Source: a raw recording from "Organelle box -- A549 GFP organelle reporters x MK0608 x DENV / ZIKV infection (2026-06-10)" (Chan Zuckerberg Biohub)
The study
Live A549 human lung adenocarcinoma cells carrying one GFP organelle marker and one mCherry virus reporter are imaged with or without virus, and with either MK-0608, described as a chemical inhibitor of viral genome replication, or its solvent DMSO.

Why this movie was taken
It is one of 16 fields of well D1, dengue virus plus 30 uM MK-0608. The comparison wells are dengue with DMSO, and uninfected with either MK-0608 or DMSO. Fields of one well may overlap and are not independent replicates. Top left: GFP-SEC61B, marking endoplasmic reticulum. Top right: label-free phase, one plane. Bottom left: mCherry pAL40, a DENV infection sensor; from general knowledge, not the record, such sensors sit on the endoplasmic reticulum and move into the nucleus once the viral protease cuts them. Bottom right: merge, GFP green, mCherry magenta. Four frames, at 0, 6, 12 and 18 h after the first; filming began a few hours after virus was added, dose not given. 0.352 µm per pixel. Spinning-disk confocal; GFP is a maximum projection that may miss part of the cells' depth. Gamma 0.7, fixed contrast; bright parts can saturate. No bleaching, drift or focus correction. Cells can move, divide or detach unseen between frames.

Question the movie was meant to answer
With virus and MK-0608 both present, what do the sensor, the endoplasmic reticulum marker and the cells do over 18 h?

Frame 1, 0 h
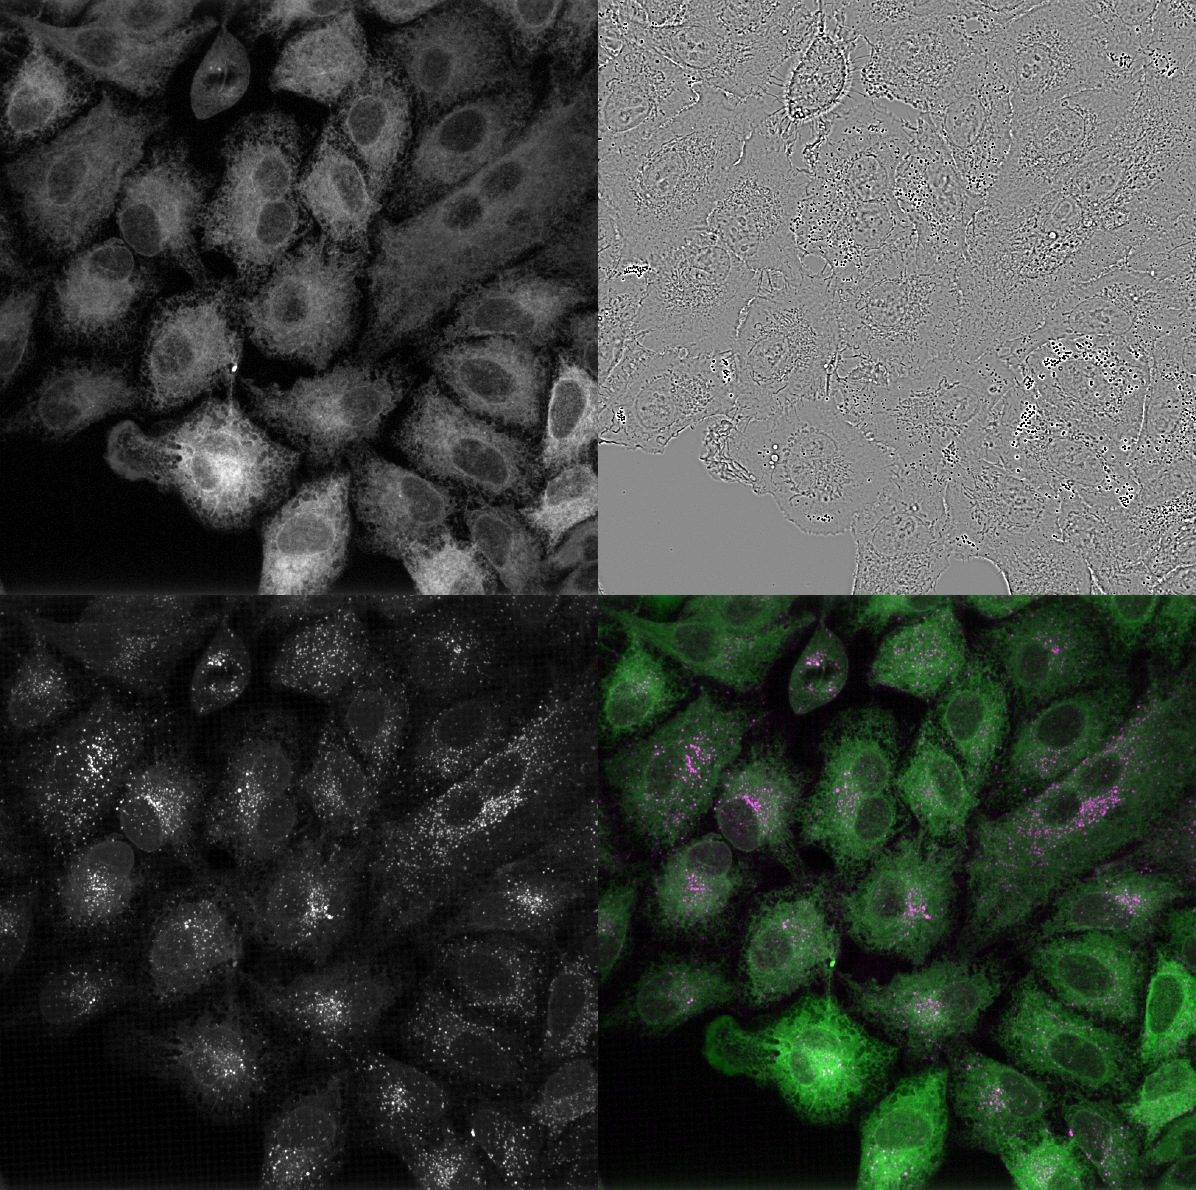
The A549 cells form a nearly confluent sheet beside bare substrate, and nothing in them yet indicates dengue infection. SEC61B, a subunit of the ER's protein-import channel, outlines an intact ER: dense around each nucleus, continuous with the nuclear envelope, and a lacy network toward the periphery. Dengue translates its polyprotein and replicates its RNA on this membrane. From other work, MK-0608 is a nucleoside analogue that stops the viral polymerase. Virus could still enter and translate its incoming genomes, but with little amplification, protease should stay scarce and the sensor uncut.

The sensor shows a faint cytoplasmic haze, slight nuclear rims and many bright puncta, often clustered beside the nucleus. No nucleus is clearly filled with it. The puncta do not follow the SEC61B network; they are probably sensor in lysosomes, where mCherry resists degradation, or aggregates. They should not be read as infection.

Expression of SEC61B varies between cells. One cell at the free edge, bright with it, extends a lobe over open substrate. A rounded cell with retraction fibres and no clear nuclear envelope is probably in mitosis. Uncut sensor is expected this early with or without drug, so this frame is only a baseline.

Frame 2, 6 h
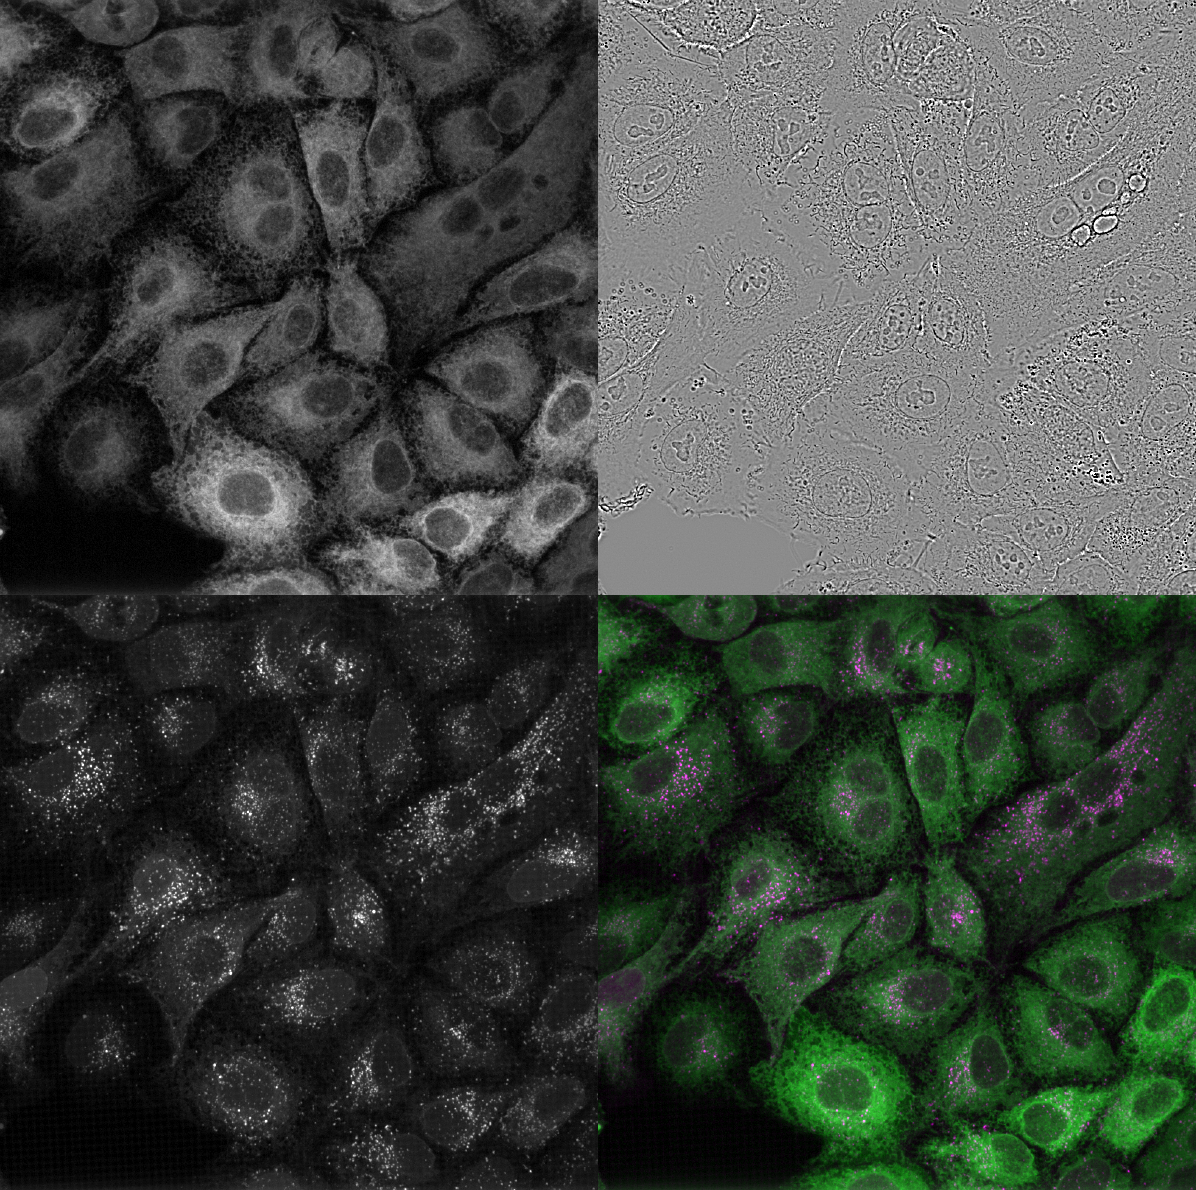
The cells are still migrating, spreading and dividing, and dengue protease activity remains undetectable in nearly all of them. Sensor puncta still cluster beside the nuclei, and most nuclei are dark or only faintly hazy. One cell at the left margin is an exception: its nucleus is diffusely brighter in the sensor channel than its surrounding cytoplasm, so viral protease may have begun releasing sensor there, though the signal is weak. This scarcity is not simply a matter of being early: in a dengue field given only DMSO, many nuclei have already filled by 6 h, whereas uninfected cells show none clearly filled. MK-0608 has therefore probably held protease down so far.

SEC61B still marks a continuous ER network and nuclear envelope, with no obvious collapse. The large binucleate cell has gained phase-distinct vacuoles beside its nuclei that exclude SEC61B, so they are probably endolysosomal or macropinocytic rather than dilated ER; one cell cannot link them to virus or drug.

At the top of the sheet a rounded cell without a nuclear envelope, its ER parted around a cleared centre, is probably in mitosis, and two rounded cells pressed together nearby have probably just divided. Two smaller adjacent cells in the centre may be older daughters. A SEC61B-bright cell at the free edge, perhaps the lobed one, is now broadly spread with ER evenly around its nucleus, as the sheet advances over bare substrate.

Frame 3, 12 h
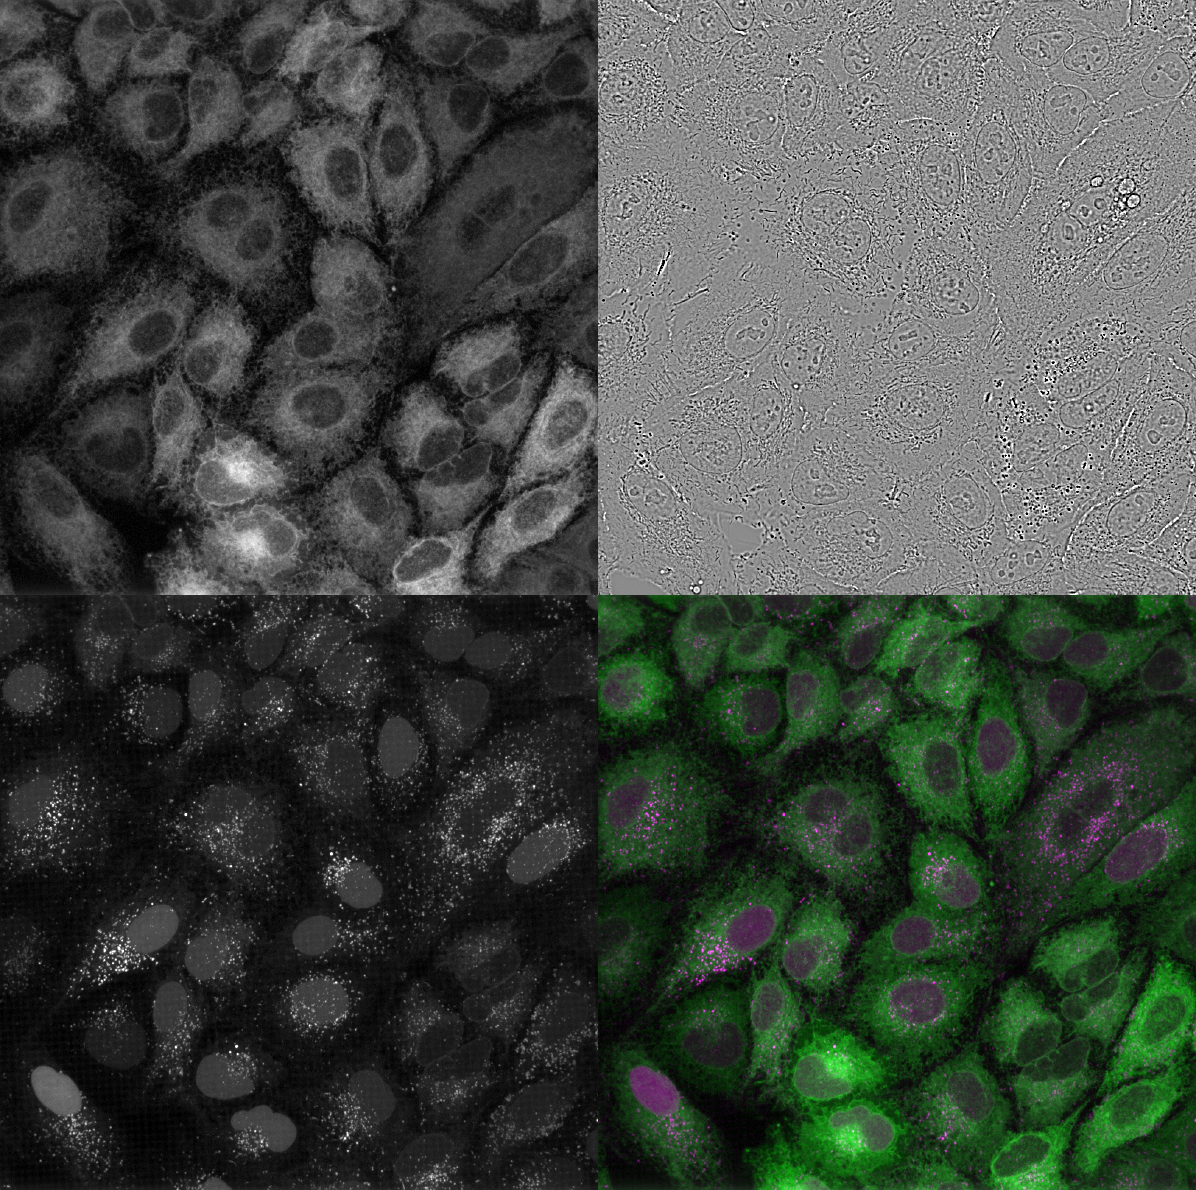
Sensor has now accumulated in many nuclei, so dengue protease is probably active in a growing minority of cells despite MK-0608. About ten nuclei are clearly and smoothly filled, most only moderately, and others are faintly so. The brightest belongs to a cell spreading into the shrinking gap, possibly the 6 h exception after migrating. Neighbours, including the large binucleate cell, keep dark nuclei, arguing against a general rise in brightness. Four smaller cells at lower right, probably daughters of two unseen divisions, also lack filled nuclei, so mitotic mixing alone is a poor explanation.

Leaky sensor or a drug effect on its own is also unlikely, because uninfected cells given MK-0608 show no clearly filled nuclei at 12 h. In a dengue field with DMSO most nuclei are filled by now, and more brightly. Cleavage here is thus delayed rather than prevented. Slow residual replication would explain that; translation of incoming genomes may contribute.

Two SEC61B-bright cells now lie where one stood at the edge, each with dense ER pressed against a sensor-positive nucleus. A division is possible, but their nuclei are not obviously smaller and another bright cell was already beside the first at 6 h. Dengue gathers ER beside the nucleus in other work (PMC10754076), yet the bright edge cell at 0 h and some uninfected cells show milder versions. Elsewhere the ER remains an intact network.

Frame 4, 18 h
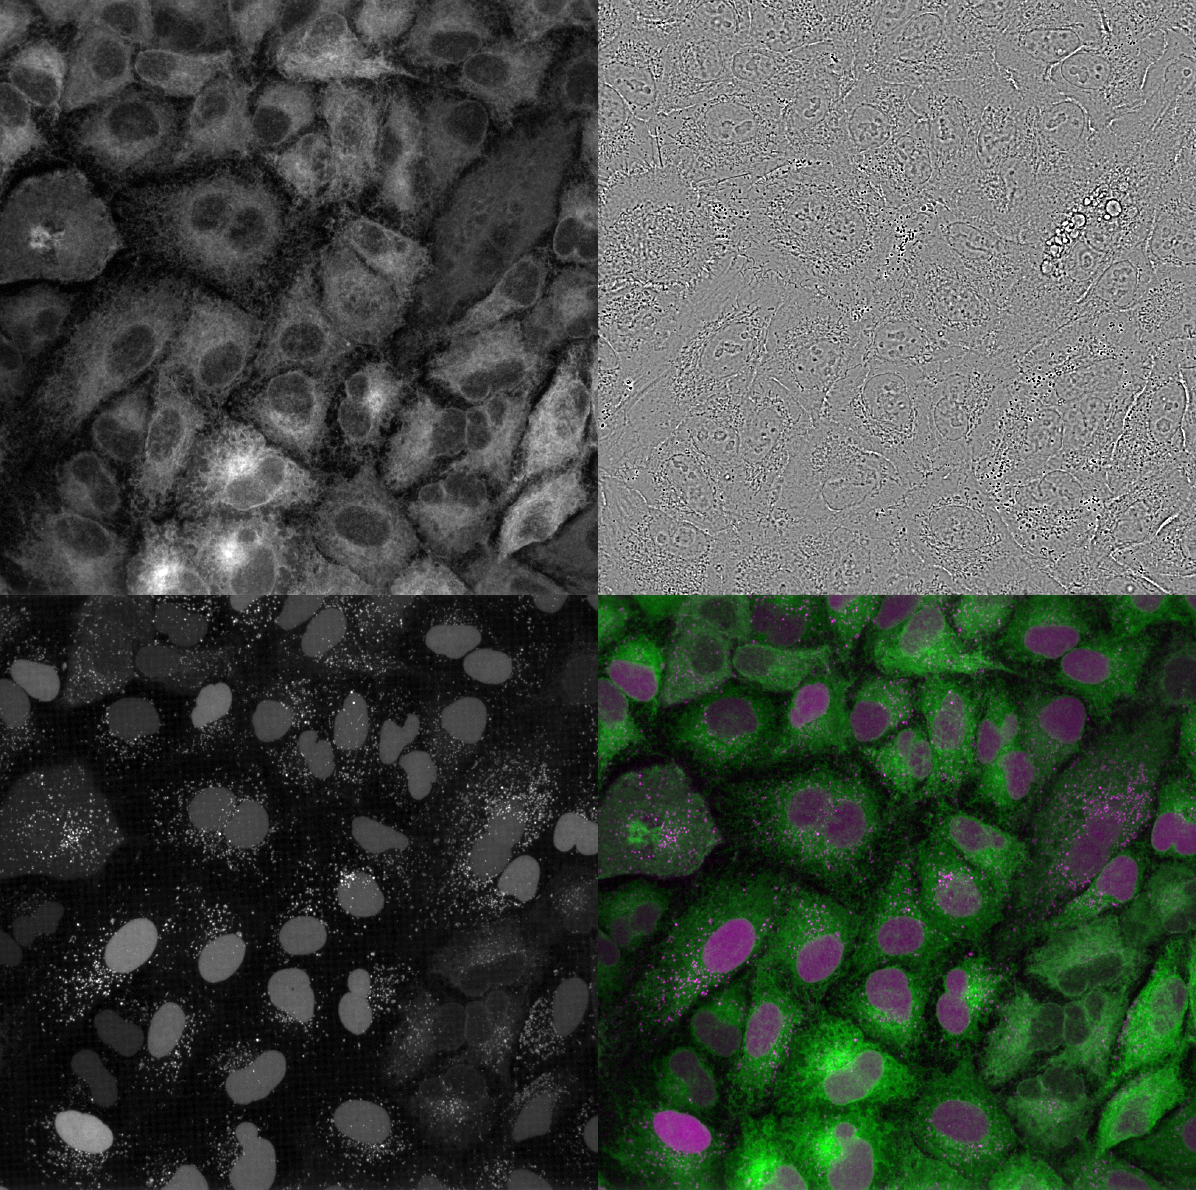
Sensor cleavage has spread to most cells, so dengue protease is active across much of the field despite MK-0608. The nuclei of both binucleate cells have now filled, so their darkness at 12 h reflected delay rather than escape. Cytoplasmic haze is low around many filled nuclei, as expected if cutting drains the ER pool. The lower-right cluster still keeps dark nuclei, faint rims and cytoplasmic haze: uncut sensor, and a useful internal contrast. Uninfected cells given MK-0608 remain uncut at 18 h, which points to virus rather than leakage. Against a dengue field with DMSO, this one trails by roughly 6 h or slightly more and its filled nuclei are dimmer on average, so the drug has probably slowed infection without stopping it.

The SEC61B-bright cells retain dense ER beside the nucleus, a third lies at the lower border, and a central cell shows it against a bilobed nucleus. Viral ER remodelling is possible in these few, but strong expression and ordinary juxtanuclear ER also give this look. Most infected-looking cells keep lacy ER, whereas with DMSO compact ER masses sit beside many nuclei from 12 h. MK-0608 therefore appears to spare ER architecture more than it spares the sensor.

A large left-hand cell has lost its nuclear outline; sensor is diffuse throughout and SEC61B clumps centrally. Mitotic envelope breakdown is likely, rupture possible. The sheet has closed its gap without obvious widespread death.

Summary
Dengue translates and replicates on the ER that SEC61B marks. The sensor, from general knowledge, is tethered there until viral protease releases it to the nucleus; a similar ER-anchored reporter in U2OS cells began moving about 8 h after infection and reached half its maximum near 14 h (PMC9640912). Here nuclei were dark or only hazy at 0 h; the bright perinuclear puncta, present in uninfected cells too, were probably lysosomal or aggregated sensor. At 6 h one nucleus had brightened slightly. By 12 h about ten were clearly filled, and by 18 h most were (over 30), including both large binucleate cells. Cytoplasmic haze faded around many filled nuclei, as expected if cutting drains the ER pool. A lower-right cluster stayed uncut.

The ER remained a network with a nuclear envelope in most cells. A few, mainly those richest in SEC61B, held dense ER beside the nucleus, which some uninfected cells also do to a milder degree. The sheet closed its gap by 12–18 h, with mitotic-looking cells at 0 and 6 h and growing groups of small cells. No widespread death was visible.

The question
Largely answered for timing. With virus and MK-0608 both present, the sensor moved into a few nuclei at most by 6 h, about ten by 12 h and most by 18 h, while ER architecture was largely preserved and the sheet stayed attached, migrated, divided and filled in. The 12 and 18 h frames show this best.

Protease cleavage is the likeliest cause: in one uninfected field with MK-0608 and one with DMSO, almost no nuclei filled in 18 h, so drug- or culture-related leakage is a poor explanation. In a dengue field with DMSO, many nuclei had filled by 6 h and most by 12 h, more brightly, and compact ER masses appeared beside many nuclei. MK-0608 therefore probably delayed cleavage by roughly 6 h or slightly more and limited ER condensation, but did not block infection. Two further fields of the drug-treated well showed the same late filling, at varying speed. The drug's triphosphate inhibits flaviviral polymerases, with reported half-maximal doses of 5–15 µM for several flaviviruses (PMC4862633), so incomplete inhibition is plausible. Whether residual replication or incoming genomes supplied the protease needs viral RNA measurements. One well per condition gives no independent replication.

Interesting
1. The uncut cluster probably descends from two neighbouring cells rich in phase-dense granules, perhaps lipid droplets. Granules alone do not protect: the smaller binucleate cell was also granule-rich at 0 h, and its nuclei filled by 18 h. Another field of this well also has an uncut group, there rich in SEC61B, which hints at family-level differences, or the parents simply escaped infection. Confidence is moderate for the contrast, low for the cause. Test by frequent lineage imaging and viral RNA FISH.

2. Several sensor-filled nuclei are lobed or indented at 18 h, but so are nuclei in the uncut cluster and in uninfected wells. Lobing is therefore not a sign of infection here; whether infection deepens it is open. Confidence is moderate. Compare nuclear shape across all four conditions, with lamin and NS3 or dsRNA staining.

3. Under MK-0608 most nuclei fill while few cells gather ER into compact masses. In Zika-infected cells such masses rise together with viral RNA (PMC10754076), so protease from limited RNA may suffice to cut the sensor but not to remodel ER. A simple delay could look the same, because the DMSO field at 6 h also had many filled nuclei without extra ER masses. Confidence is low to moderate. Test with longer filming and dsRNA staining.

Sensor puncta do dim by 18 h, but they dim similarly in uninfected wells, so cleavage need not be the cause.

